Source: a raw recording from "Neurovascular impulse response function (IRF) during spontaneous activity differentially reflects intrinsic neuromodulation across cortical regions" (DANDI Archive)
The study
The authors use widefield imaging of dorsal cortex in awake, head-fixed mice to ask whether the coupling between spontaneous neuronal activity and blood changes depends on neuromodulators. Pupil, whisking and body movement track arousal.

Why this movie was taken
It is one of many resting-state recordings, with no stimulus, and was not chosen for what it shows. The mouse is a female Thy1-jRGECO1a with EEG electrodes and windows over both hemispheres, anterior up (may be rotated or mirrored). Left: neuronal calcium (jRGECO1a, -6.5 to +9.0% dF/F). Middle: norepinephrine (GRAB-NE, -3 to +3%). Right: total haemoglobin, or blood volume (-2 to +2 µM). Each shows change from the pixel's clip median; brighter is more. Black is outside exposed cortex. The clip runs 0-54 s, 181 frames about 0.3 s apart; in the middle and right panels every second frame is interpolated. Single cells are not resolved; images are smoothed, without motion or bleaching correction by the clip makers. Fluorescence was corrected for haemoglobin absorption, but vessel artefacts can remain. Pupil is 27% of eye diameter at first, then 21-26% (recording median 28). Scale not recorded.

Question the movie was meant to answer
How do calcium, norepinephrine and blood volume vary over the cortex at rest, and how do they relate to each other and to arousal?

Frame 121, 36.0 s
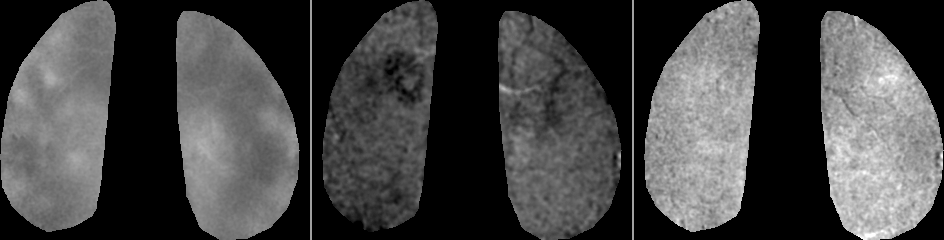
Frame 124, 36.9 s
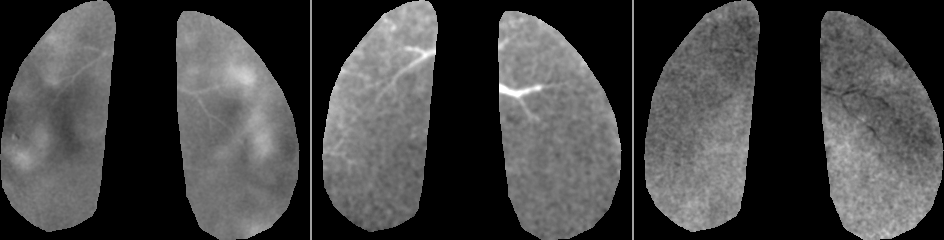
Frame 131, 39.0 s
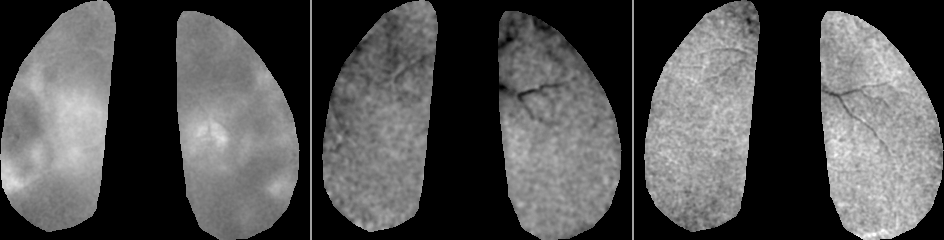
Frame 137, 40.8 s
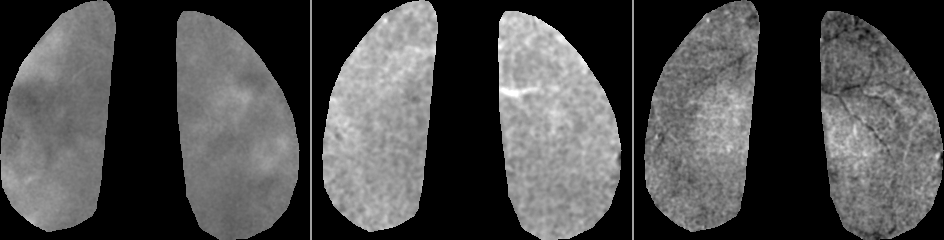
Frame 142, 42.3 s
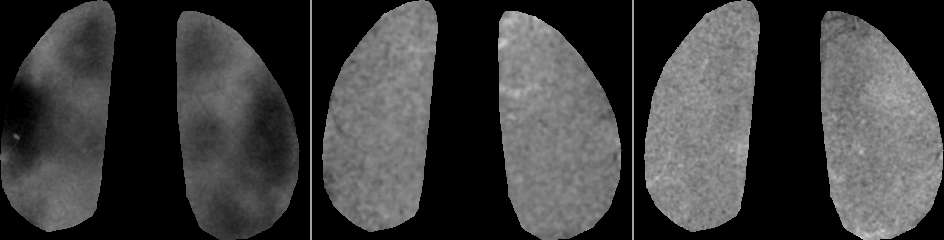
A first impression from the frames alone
A thin oblique strip stays active between two silent cortical territories. Seen: a narrow oblique band or wedge is active at 32.4, 43.2, 44.7, 50.7 and 52.5 s, in about the same place each time, while cortex on one or both sides is low. A similar band lies opposite at 52.2-52.5 s. At 44.7 s its border with silent lateral cortex is unusually sharp for a scattering widefield signal. Note 18 mentions one instance, but not that it recurs. Inference: the strip could be a border area, such as dysgranular cortex between whisker and limb maps, that escapes suppression of the granular areas. It could also be a site where activity is handed between territories, or the moving front of a wave caught at 0.3 s sampling.

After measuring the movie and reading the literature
A fixed thin strip in mouse touch cortex
In two recordings of one resting mouse, a narrow slanting strip of cortex on each side, probably between the whisker and limb maps, stays in one place and carries a small calcium signal partly shared with its mirror strip, but it rarely lights up alone.

What cannot be tested comes first. There is no histology, body map or scale, and the source paper could not be read, so calling this strip dysgranular cortex is inference. The strongest claim I keep concerns one mouse: in 2 of 2 recordings a narrow bilateral strip occupies a fixed place and carries a small signal beyond its flanks. In 0 of 2 other mice tested was that own signal found.

The first reader cited five times. At two, frames 109 (left) and 176 (both sides), the strip exceeds both flanks; at three (145, 150, 170) the line lies on a slope between active medial and low lateral cortex. Even 109 is a tongue from bright anterolateral cortex. Over both recordings, 10 frames show the strip more than 1% above both flanks on some side, and only one does so bilaterally.

The place is stable. A seed on one side recovers an elongated, mirrored domain about 20 degrees from the long axis, and vessel registration aligns the second recording within a pixel or two. Correlations across the strip peak at zero lag, against a slow sweep; faster movement is hidden by 0.3 s sampling. It follows no vessel.

The main rival is a gap between two domains, blurred by scatter and sharpened by filtering. Flanks explain 88-94% of the strip's variance, and a strip painted in from its surroundings still keeps a homotopic correlation of 0.44. Against this, painting in removes the elongation, and the residual after removing flanks and global mean is shared across hemispheres (0.60 and 0.58, shift maxima 0.27 and 0.23). Yet ordinary homotopic coupling is strong too: control lines have a 95th percentile of 0.55-0.56, so the strip is at or just above it. Right-side bright events are no more frequent than on control lines, and dark troughs cluster on the strip as well, which would suit low gain.

Escape from suppression is not supported: when lateral cortex is low, the strip averages between its neighbours. Coupling to a medial frontal spot is a post-hoc lead.

A similar shape is clear in one of three other mice, weak in one and wedge-like in one, after picking the most elongated domain. Nearest in print, mouse dysgranular cortex responds differently from barrels (PMC9243138), and tracing places such a zone beside the barrel field (PMC5938399). What remains new is a modest description of spontaneous activity in probably known anatomy.

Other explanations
1. Gap between two independently varying domains, plus scatter and spatial filtering. For: flank R2 0.88-0.94; inpainted strip keeps homotopic DoG r 0.44 against 0.54 real; other mice show no extra residual; accounts for 3 of 5 cited frames. Against: inpainting cuts elongation from 2.9-4.3 to 1.5-2.3 and roughly halves the contrast; residual shared across hemispheres at 0.58-0.60. As whole cause: 0.25.
2. Low response gain in the strip, so that it looks bright when neighbours fall. For: strip >0.5% below both flanks in 6, 8, 8 and 2 of the 29-36 frames with both flanks >1%; troughs cluster there. Against: strip itself positive and above both flanks at 109 and 176; not raised on average when both flanks are < -1%. 0.1 as main cause, more as a contributor.
3. Wavefront caught at 0.3 s. For: single-frame events; faster motion unresolved. Against: same line across events and recordings, zero lag. 0.07.
4. Vessel or haemoglobin artefact. Against: no vessel on the line; GRAB and HbT contrast not homotopic. For: left HbT contrast correlates weakly with calcium, r up to 0.26 at about 1 s, which would also fit ordinary coupling. 0.03.
5. A body-part map (trunk, face) rather than dysgranular cortex: within the 0.55, not excluded.

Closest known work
Nearest, PMC9243138 (passages opened): in mouse, dysgranular cortex next to the barrel field responds differently from barrels (noxious input; electrodes, intrinsic imaging). Same: a functionally distinct border territory. Differs: evoked, no spontaneous bilateral strip. Left as new: only a description of a spontaneous, partly homotopic strip residual in one mouse.
PMC5938399 (passages opened): barrel layer 2/3 axon hotspots in a dysgranular zone immediately medial to the barrel field, and in whisker motor cortex. Same: likely position. Differs: anatomy only.
PMC6021490 (passages opened): rat dysgranular zone between vibrissa and forepaw maps sends horizontal axons through S1 and into motor cortex. Same: place and motor link. Differs: rat tracing.
PMC7179949 (passages opened): LocaNMF demixes widefield data by atlas area; the passages read mention no such strip.
PMC9313034, PMC13485306 (abstracts seen, not opened): dysgranular zone in rat neuropathic pain; barrel and septal firing in mouse.

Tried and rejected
- 'Often isolated': strip >1% above both flanks in only 3 L and 2 R of 181 main frames.
- 'Active while neighbours are suppressed': averages are intermediate.
- Homotopic DoG correlation as proof: inpainting keeps 0.44, and medial offsets reach 0.47-0.61.
- Spatial ICA: a mirrored strip appeared unseeded in the main movie, mixed with other blobs; no such clean component in the two other movies tested.
- Hessian ridge maps: noisy, mark domain edges too.
- First analysis of rec_16137795 used a wrong panel edge; redone.
- Partial maps with flank regressors show a broad homotopic peak partly shaped by the regressors, so width was not read from them.
- Processing: clip-median subtraction removes fixed anatomy and makes 'active' relative; smoothing and scatter blend neighbours, and spatial filtering can make a strip between two blobs (tested by inpainting); taking every third frame hides fast motion; each movie is a 54 s excerpt. GRAB and HbT are half interpolated, so they are weak controls.

